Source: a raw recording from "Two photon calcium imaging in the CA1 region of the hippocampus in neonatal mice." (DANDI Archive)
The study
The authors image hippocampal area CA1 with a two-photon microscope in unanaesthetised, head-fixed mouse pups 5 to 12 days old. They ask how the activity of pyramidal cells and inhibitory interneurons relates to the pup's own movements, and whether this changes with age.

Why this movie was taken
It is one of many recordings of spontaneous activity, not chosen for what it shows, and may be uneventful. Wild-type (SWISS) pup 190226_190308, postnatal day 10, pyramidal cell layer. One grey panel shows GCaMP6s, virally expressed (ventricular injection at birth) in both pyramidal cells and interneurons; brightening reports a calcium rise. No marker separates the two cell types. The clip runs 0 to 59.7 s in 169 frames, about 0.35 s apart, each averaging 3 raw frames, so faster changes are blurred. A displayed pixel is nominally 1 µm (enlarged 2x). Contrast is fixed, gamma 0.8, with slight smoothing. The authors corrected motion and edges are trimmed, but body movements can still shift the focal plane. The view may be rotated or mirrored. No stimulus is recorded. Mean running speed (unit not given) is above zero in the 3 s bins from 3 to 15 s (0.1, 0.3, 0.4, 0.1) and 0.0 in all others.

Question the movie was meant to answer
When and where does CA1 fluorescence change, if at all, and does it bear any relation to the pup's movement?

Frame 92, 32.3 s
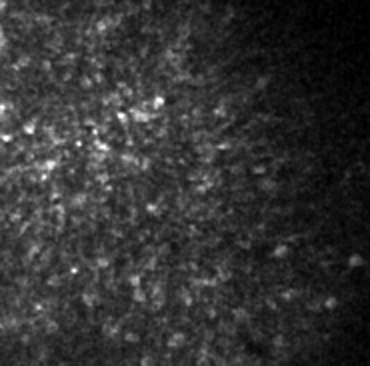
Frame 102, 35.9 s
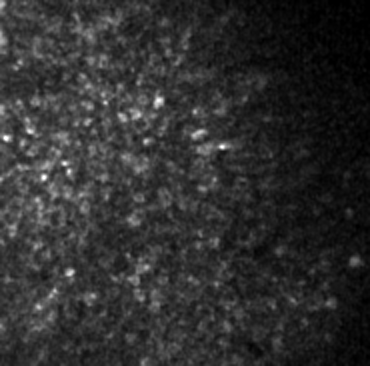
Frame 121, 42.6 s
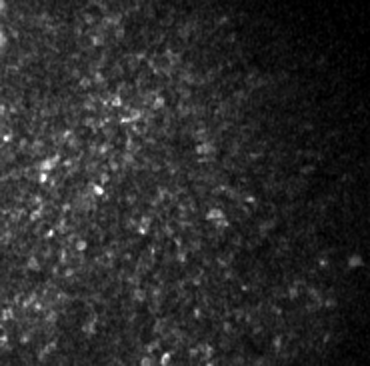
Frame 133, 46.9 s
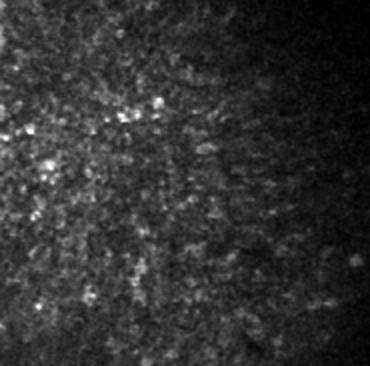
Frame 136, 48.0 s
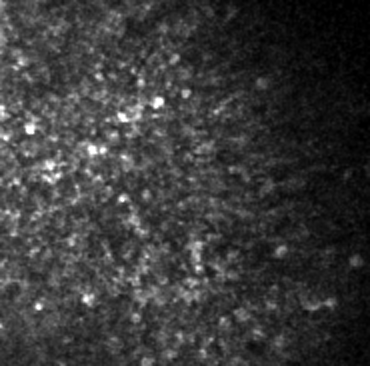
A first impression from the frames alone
The same somata are bright in both large layer-wide events. Frames: comparing 32.3 to 34.1 s with 46.9 to 48.0 s, at least four somata (two in the upper cluster, two near the well-labelled edge) are bright at matching positions in both events. Several are faint or not distinct in the sampled frames between events (42.6 to 45.8 s). A dim-side soma and a spot near the lower edge also appear in both. The notes describe each event's cells separately and do not report this match. Inference: the population bursts may repeatedly recruit a preferred set of cells, an early assembly, rather than a random sample. The main alternative is that the tissue returned to the same depth in both events, revealing the same cells and more out-of-focus light. The steady dim-side soma, which was nearly lost in an earlier plane, changes little through both events, which argues against a large plane change but not a small one.

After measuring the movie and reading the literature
Some neurons join both large hippocampal bursts
In one recording of one 10-day-old mouse pup at rest, 6 of the 20 most strongly brightening hippocampal cells were the same in two large bursts 15 seconds apart, where about 2 would be expected by chance, but why they repeat is untested.

What came out against the finding, first. Only two large rest bursts exist in this clip, so whether bursts habitually reuse cells cannot be tested. Restricting to frames matched for focus left 4 of 20 shared cells, expected 1.6, p 0.06. Regressing out local neuropil over all frames abolished the overlap (1 of 20), although that test also removes real burst activity. The pup's two movies could not be aligned.

What is seen. CA1 brightened across the layer near 33 and 48 s, after running stopped. The image did not slide. Nine of the ten strongest shared somata have matching outlines in both bursts; the core soma at 92,149 does not. Six of the 20 strongest responders are common, expected 1.7; among the top 80, 35, expected 18.3. No other window pair at a similar lag in this late period reached six (0 of 146). Still, 14 of 20 do not repeat, and rank correlation across all cells is only about 0.2.

Is it focus? Probably not mainly. In each burst 2 regions lost raw light while 93 and 174 gained; running made 15 fall and 30 rise. Subtracting the steady dim soma's trace left 5-6 of 20. Cells rise at different moments. A small shared shift remains possible, and the fine structure of the two bursts is more alike than either is to the frames between.

Why these cells? Untested. They were not significantly more active at other times (16% against 8% of frames, p 0.13), and matching on outside activity kept the overlap. That speaks against simple busy cells, but two bursts cannot show coupling. Smaller rises at 27.7, 39 and 58 s shared no excess, and onset order was not kept. Cell type is unknown.

Elsewhere, one of three burst pairs in the same pup's other movie shared 7 of 20 by one measure but 4, its random 95th percentile, by another. None of 33 pairs in four other pups passed p 0.05 in the final test. I claim nothing beyond this burst pair.

Processing: averaging three raw frames and slight smoothing cannot create matching cells 15 s apart, but blur onset order; fixed contrast clips the brightest somata; the authors' motion correction leaves depth uncorrected; the one-minute excerpt limits the count to one pair.

The nearest paper opened reports almost random recruitment with a few recurring motifs at P11; this is one more example compatible with that. The source paper, as searched, does not measure reuse.

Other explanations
1. Coupled early assembly, about 20%. For: overlap survives matching on outside activity and extends to 35 of top 80. Against: rank correlation about 0.2; onset order not kept (rho 0.37, p 0.30, n=10); 14 of top 20 differ; smaller events do not reuse them.

2. Same depth regained, about 15%. Against: 2 regions fall and 93 and 174 rise in raw light in the two events, versus 15 and 30 in the 4-9 s running window (the 10 s window is less telling, 4 and 52). The dim soma reads 84/92/80 and 87/87/72 around the events and 15-45 at its running dips. Removing its trace leaves 5-6 of 20. Baseline images before the two events are not unusually alike (0.56; 0.40-0.83 in other pups). For: plane-matched frames give only p 0.06; E1-E2 fine-structure correlation (0.64) exceeds either with 43-46 s (0.46, 0.51); no overlap at all between the 12 s rise, during running in another plane, and 33 s; one landmark cannot exclude small shifts.

3. Bright labelling or neuropil contamination, about 20%. For: all-frame neuropil regression leaves 1 of 20; events are diffuse; clipping. Against: dark-side cells 279,251 and 329,303 repeat with little local neuropil; quiet-fit regression leaves 4 against 1.5; peak-brightness strata leave 6 against 2.3.

4. Chance plus post hoc choice, about 5%. Against: lag-matched windows never reach 6 (0 of 146). For: random window pairs reach 7 in this movie and up to 11 in other movies.

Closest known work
PMC9762703 (nearest; opened by passages): two-photon imaging of neonatal mouse CA1. Second-week network bursts recruit pyramidal cells almost randomly, with some significant recurring motifs, fewest at P11 (2.5 per field; 5.9 at P4, 7.0 at P18). Same: region, age, mostly non-repeating membership with some repeats. Different: they tested motifs over about 20 min in pyramidal cells. What is left as new is only one further example, one burst pair in one P10 pup, with cell type unknown.

PMC7486410 (opened by passages): early-born GABA hub cells are preferentially recruited in CA1 synchronous events in vivo (adult). A candidate identity only.

PMC9363116 (source, opened by passages): SCEs, no membership reuse found.

PMC7438055, PMC11489827, PMC5572250 (in search results, not opened).

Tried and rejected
Withdrawn: my earlier claim that the overlap sits in only 10-20 cells. It came from dropping cells ranked by their joint response, which removes overlap by construction; scanning list size shows excess up to 80 cells. Also weakened: the contrast between this pup and others. XY drift excluded. Conserved onset order not supported. Independent circular shift (34 against 7.5) not used, as it also destroys synchrony. Registration between the pup's two movies failed: 5.2 against 4.7-4.8 for unrelated pups and 12.7-16.4 within the movie. One registration script returned no output. Early-versus-late comparison uninformative, as running changed the plane.

